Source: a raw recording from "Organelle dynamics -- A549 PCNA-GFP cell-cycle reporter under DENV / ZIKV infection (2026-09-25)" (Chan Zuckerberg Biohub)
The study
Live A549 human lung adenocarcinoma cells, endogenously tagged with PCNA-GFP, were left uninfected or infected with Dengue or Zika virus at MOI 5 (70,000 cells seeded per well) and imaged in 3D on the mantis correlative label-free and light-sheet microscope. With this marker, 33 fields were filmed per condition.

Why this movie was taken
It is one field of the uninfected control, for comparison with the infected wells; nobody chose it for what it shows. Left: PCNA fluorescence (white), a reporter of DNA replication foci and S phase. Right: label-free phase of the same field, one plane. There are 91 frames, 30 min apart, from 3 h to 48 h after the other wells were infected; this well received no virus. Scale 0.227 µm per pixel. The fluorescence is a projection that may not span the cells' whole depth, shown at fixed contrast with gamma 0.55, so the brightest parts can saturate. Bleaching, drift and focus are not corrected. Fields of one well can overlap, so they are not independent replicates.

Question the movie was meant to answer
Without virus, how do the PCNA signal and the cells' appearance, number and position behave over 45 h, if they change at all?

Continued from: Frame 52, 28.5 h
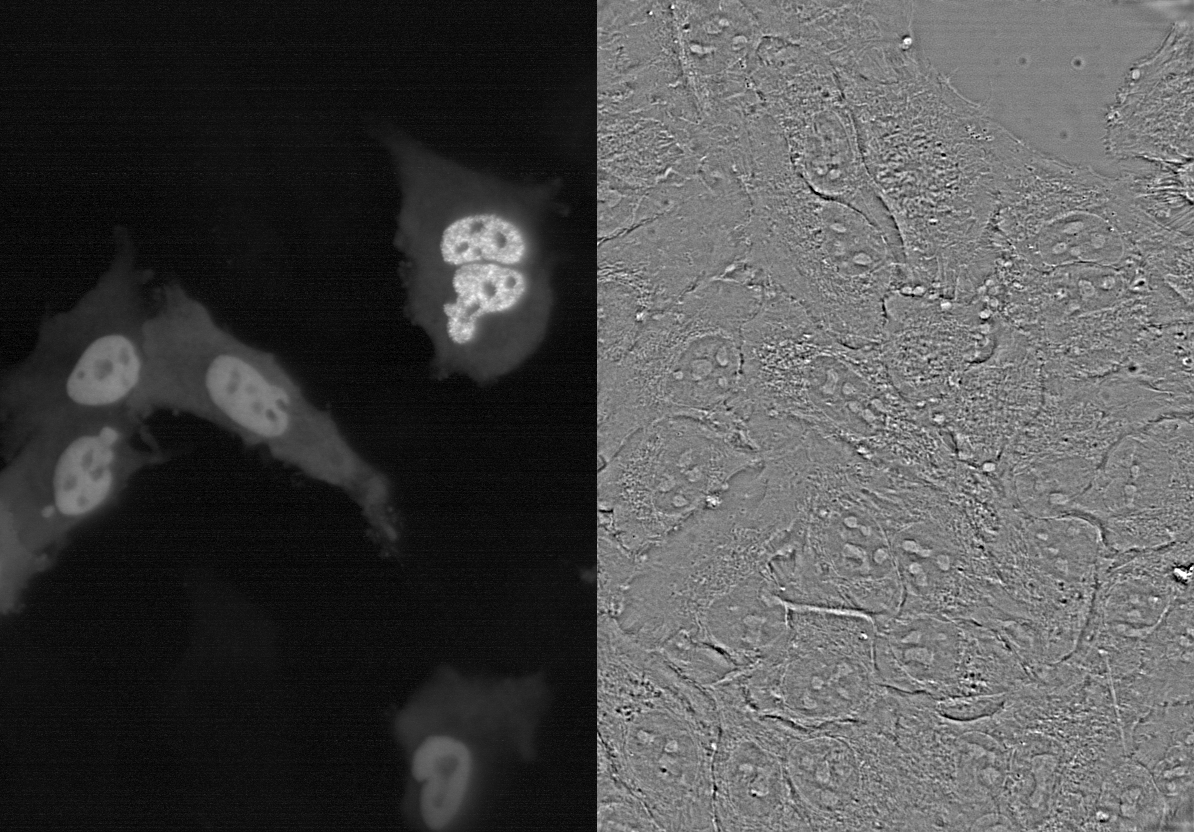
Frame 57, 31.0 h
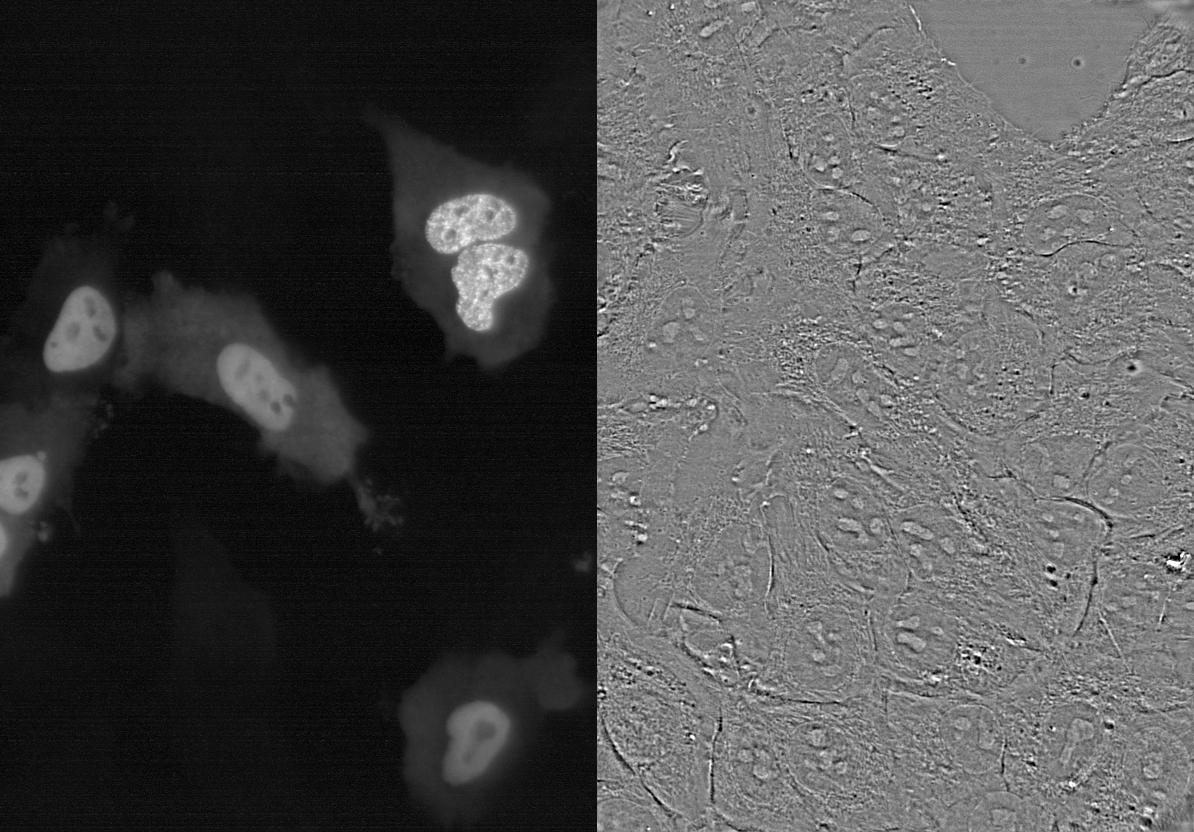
The bright cell's two daughters continue S phase, about 6.5 and 5 h after their foci appeared. The foci stay fine and crowded, with no clear coarsening by 31 h, so both are probably still in early to mid S. The lower nucleus fills out as the neck between its lobes widens.

All other clearly labelled nuclei keep smooth PCNA. The newest daughters are about 5 h into G1 and the first daughters have gone 22 h without foci, strengthening the case for a pause. The bud-bearing daughter slides partly out of the field, taking its far-pole body from view, while the bud at its near pole rounds into a small PCNA-positive body against the nucleus; this is probably chromatin pinching off toward a micronucleus. The elongated cell withdraws its tail to a thin stalk with fragments at its tip, while its nucleus shifts only about 3 µm.

By 29 h an unlabelled cell beside the open substrate has become two blebbing halves with retraction fibres; these flatten by 30 to 30.5 h, supporting division. Surrounding cells advance, narrowing the remaining gap.

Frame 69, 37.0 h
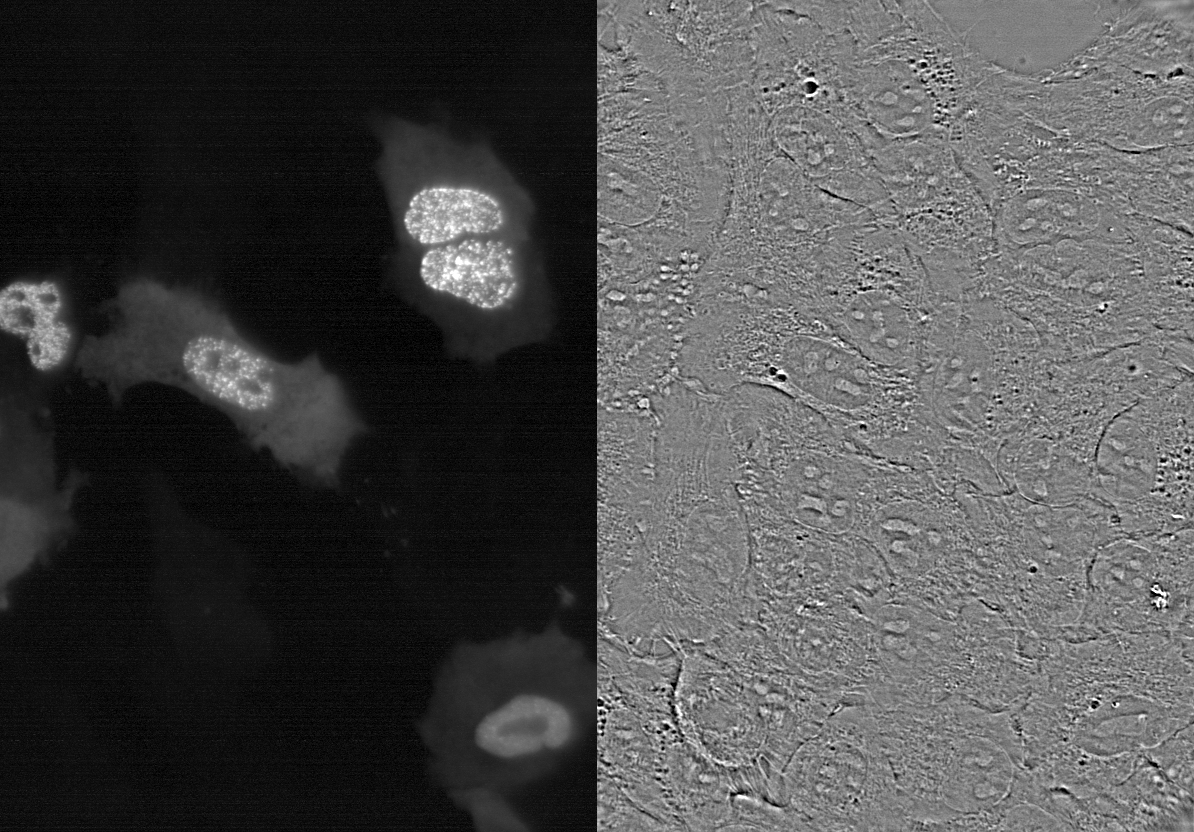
The long-G1 elongated cell finally commits to replication. Its nucleus is smooth at 36 h, faintly speckled at 36.5 h and filled with PCNA foci at 37 h, as clamps are loaded at many origins. It can be followed without a break from the first cell's division at 9 h, so its G1 lasted about 27.5 h and its suspected pause was reversible; its sister, the lower labelled cell, stays smooth. The newest daughters overtake both: the bud-bearing nucleus is speckled at 32 h and filled with foci by 32.5 h, its sister by 35 h, giving G1s of roughly 6 and 9 h. The bud therefore did not block S entry.

The bright cell's daughters remain in S after about 12.5 and 11 h, with coarser foci suggesting mid to late S.

Three barely tagged cells divide. One rounds at 31.5 h and is two halves at 32 h, another rounds at 33 h and splits by 33.5 h, and a third rounds at 34.5 to 35 h with a metaphase-like central band that excludes PCNA, then forms two adjoining bodies at 35.5 h that flatten by 36 h. The gap keeps closing.

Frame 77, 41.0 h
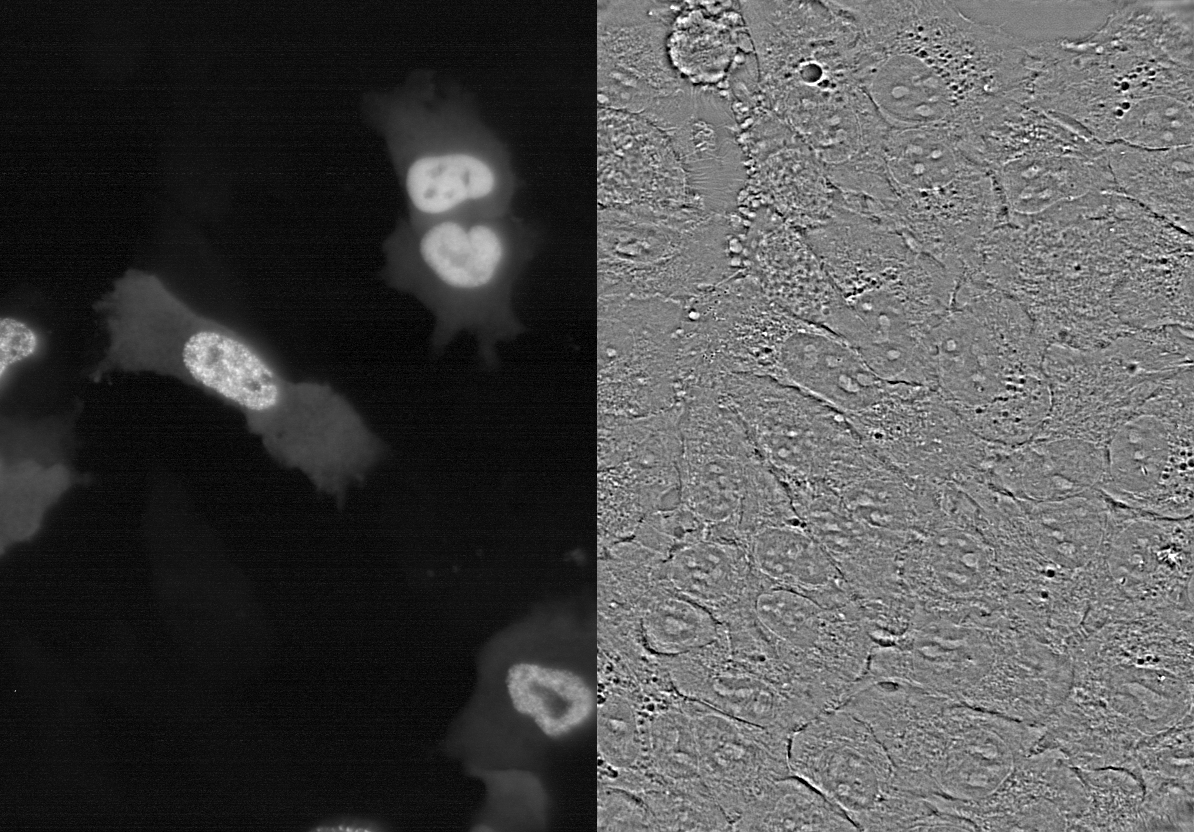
The bright cell's two daughters finish S phase and enter G2. The lower nucleus's PCNA foci coarsen through 38.5 h, fall to a few spots at 39 h and are gone at 39.5 h; the upper lags by about half an hour and is smooth by 40 h. Their S phases lasted about 15 and 14 h, so the lag at entry shrank but persisted.

The lower labelled cell, smooth at 37 h, shows foci by 37.5 h, within about an hour of its sister. Such close timing after roughly 28 h of G1 suggests that they inherited a shared delay, perhaps from their mother; it also shows both pauses were reversible. In unperturbed RPE1 cells, sisters' G1 lengths and p21 levels are correlated (PMC5364389). In the elongated sister, foci become finer and more crowded, fitting early S.

Division is frequent in the nearly closed sheet. One unlabelled cell contracts at 39 h, blebs at 39.5 h and is flat by 40 h, and another contracts at 39.5 h beside two blebbed bodies that flatten by 40.5 h; both plausibly divide. A faintly labelled cell contracts at 40 h and appears at 40.5 h as two adjoining, blebbing bodies, strongly supporting division; these spread by 41 h. Another cell is round and blebbed at 41 h, its fate unclear.

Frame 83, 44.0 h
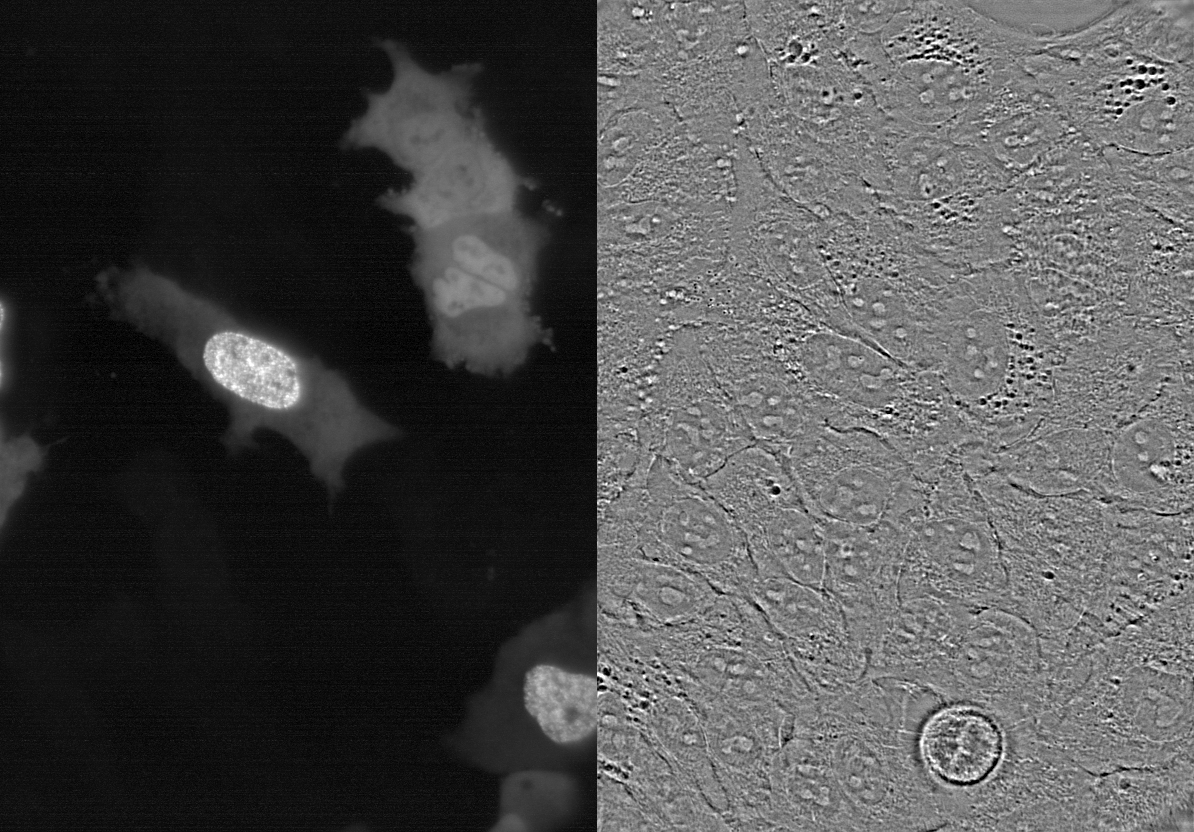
The bright cell's two daughters leave G2 and divide half an hour apart. At 41.5 h a clear gap parts them: PCNA fills both, the lower already round, the upper still drawing in, so both envelopes have probably opened. The lower is two blebbing halves by 42 h, the upper, round at 42 h, by 42.5 h; each divides on its own, so they are two cells. G2 lasted about 1.5 to 2 h, and their cycles about 28.5 and 29 h, mitosis to mitosis.

The lower daughters' closely apposed nuclei concentrate PCNA by 42.5 h and regain nucleoli, entering G1; by 44 h they hold over twice the cytoplasmic level. The upper daughters' nuclei are barely enriched at 44 h, so import seems slower there, as after their mother's division.

The elongated sister's fine foci are crowded about 7 h into S, and the lower sister also stays in S. An unlabelled cell contracts and blebs, then flattens by 43 h, plausibly dividing. Another rounds by 44 h with a central bar resembling a metaphase plate. Neighbours cover the side channel, so division continues near confluence.

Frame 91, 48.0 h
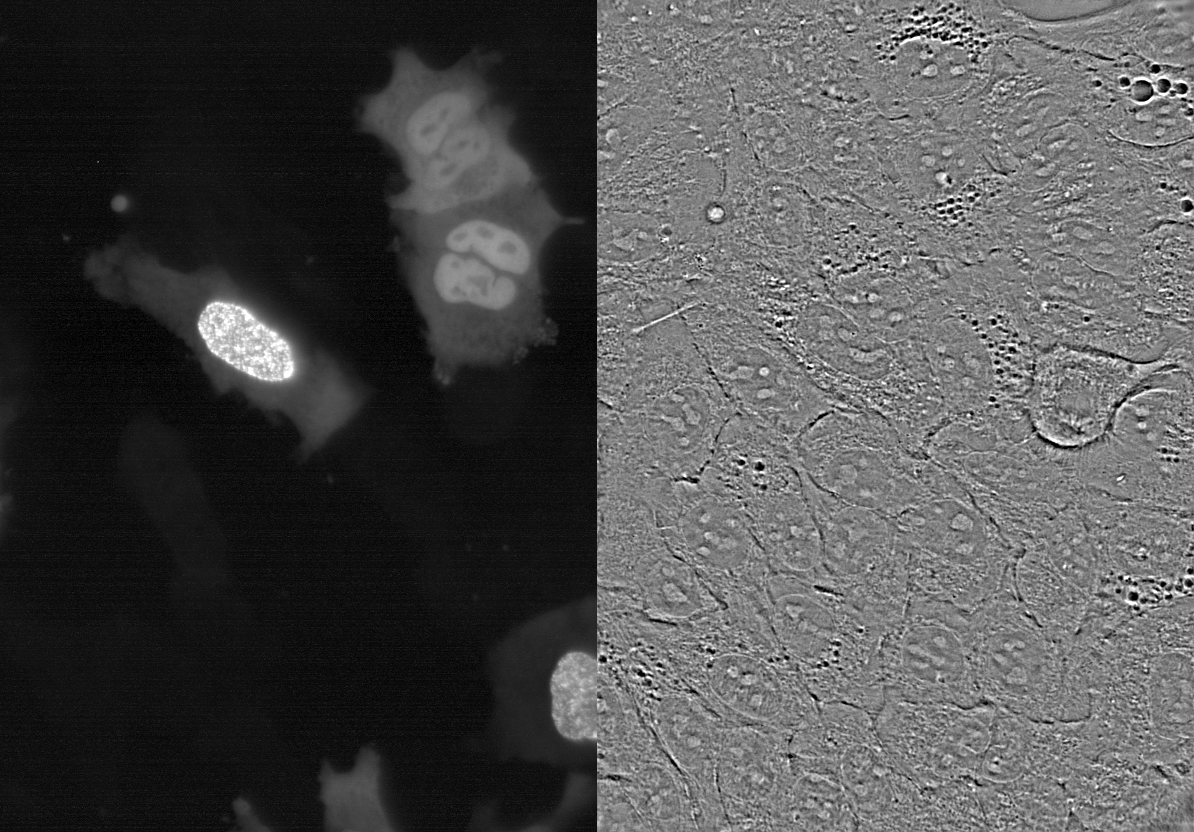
The bright cell's four granddaughters settle into early G1, with the two pairs rebuilding their nuclei at different rates. The lower pair's PCNA becomes smoother and more nuclear around distinct nucleoli, reaching about three times the cytoplasmic level. The upper nuclei sharpen slowly and are still less than twice their cytoplasm at 48 h, 5.5 h after division, so import or nuclear regrowth is probably slower, although overlying cytoplasm could mask it. Unresolved boundaries within each pair do not prove failed cytokinesis, as their parents showed.

The elongated sister is about 11 h into S. Its foci grow coarser and brighter by 47.5 to 48 h, fitting mid S; its sister also remains in S.

The unlabelled cell with a central bar splits in two by 44.5 h, confirming metaphase, and flattens by 45.5 h. Another, round at 45.5 h, blebs at 46 h and flattens by 46.5 h, plausibly dividing. Two more contract, one at 44.5 h that respreads and one at 48 h whose fate is not seen. Elsewhere, one cell's vesicles become fewer and larger, probably lipid droplets or vacuoles fusing, without virus. Proliferation thus continues to the end in a nearly confluent sheet.

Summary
PCNA clamps polymerases onto DNA, so its pattern follows each cell through the cycle: smooth nuclear signal in G1 and G2, foci in S, and spread through the cell in mitosis. The population is unsynchronised, and only a minority carries clear tag. One labelled cell finishes S at about 5 h, rounds at 8.5 h and is two daughters at 9 h. The bright cell divides at 13 to 13.5 h; its two daughters replicate from 24.5 and 26 h, finish at 39.5 and 40 h and divide at 42 and 42.5 h, leaving four nuclei in early G1 at 48 h. The neighbouring pair spends about 15.5 and 18.5 h in S and divides near 25.5 h. The first cell's daughters wait about 28 h in G1, enter S at 36.5 to 37.5 h and are still replicating at the end. About ten barely labelled or unlabelled cells also visibly split. Division, spreading and migration together turn patchy sheets with open substrate into a nearly confluent layer.

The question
The movie answers this clearly for the pattern, partly for rates. Without virus, PCNA keeps cycling between smooth, focal and dispersed states: foci at 3 and 37 h, a dispersed mitotic or early post-mitotic state at 14 and 26 h, and both G1 and S nuclei at 48 h. Cell number rises, and open substrate falls from about a quarter of the field at 3 h to less than a tenth by 21 h and about 1% or less by 40 h. Cells crawl, some out of the field. Rounding and blebbing are mostly transient, and no death is evident. Dimming at mitosis mainly reflects dilution and a projection that misses part of the round cell: in the first cell the total signal halves at rounding and is back to about 90% within two hours. One field with few labelled cells, migration and uncorrected bleaching cannot give population rates or show any difference from infected wells.

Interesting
1. G1 ranged from about 6 to 28 h, yet two sisters, followed without a break from their birth, entered S within about an hour of each other after 28 h. They may have inherited a delay, perhaps through p21 induced by replication stress in their mother: sisters' G1 lengths and p21 levels correlate in RPE1 cells (PMC5364389), and A549 cells can pause in a p21-dependent quiescence without treatment (PMC11876327). Timing and sisterhood are fairly sure; the cause is a guess. Test with live p21 and CDK2 reporters in tracked lineages.

2. S phase lasted about 14 to 18.5 h in four cells, and about 12.5 h in two cells of another uninfected field of this well. Replication stress, the tag or light exposure could slow it, so it may be a property of the assay. The durations are reliable to about an hour, the cause is a guess. Test with lower light doses, untagged cells pulsed with EdU, and fork-speed assays.

3. A daughter with a budded nucleus and an adjacent PCNA-positive body entered S by 32.5 h, before its sister, while another lobed nucleus filled out and later divided. Nuclear deformity therefore did not block cycling. The body is probably a micronucleus or a bud becoming one, with moderate confidence. Test with H2B and lamin markers, centromere staining and cGAS.

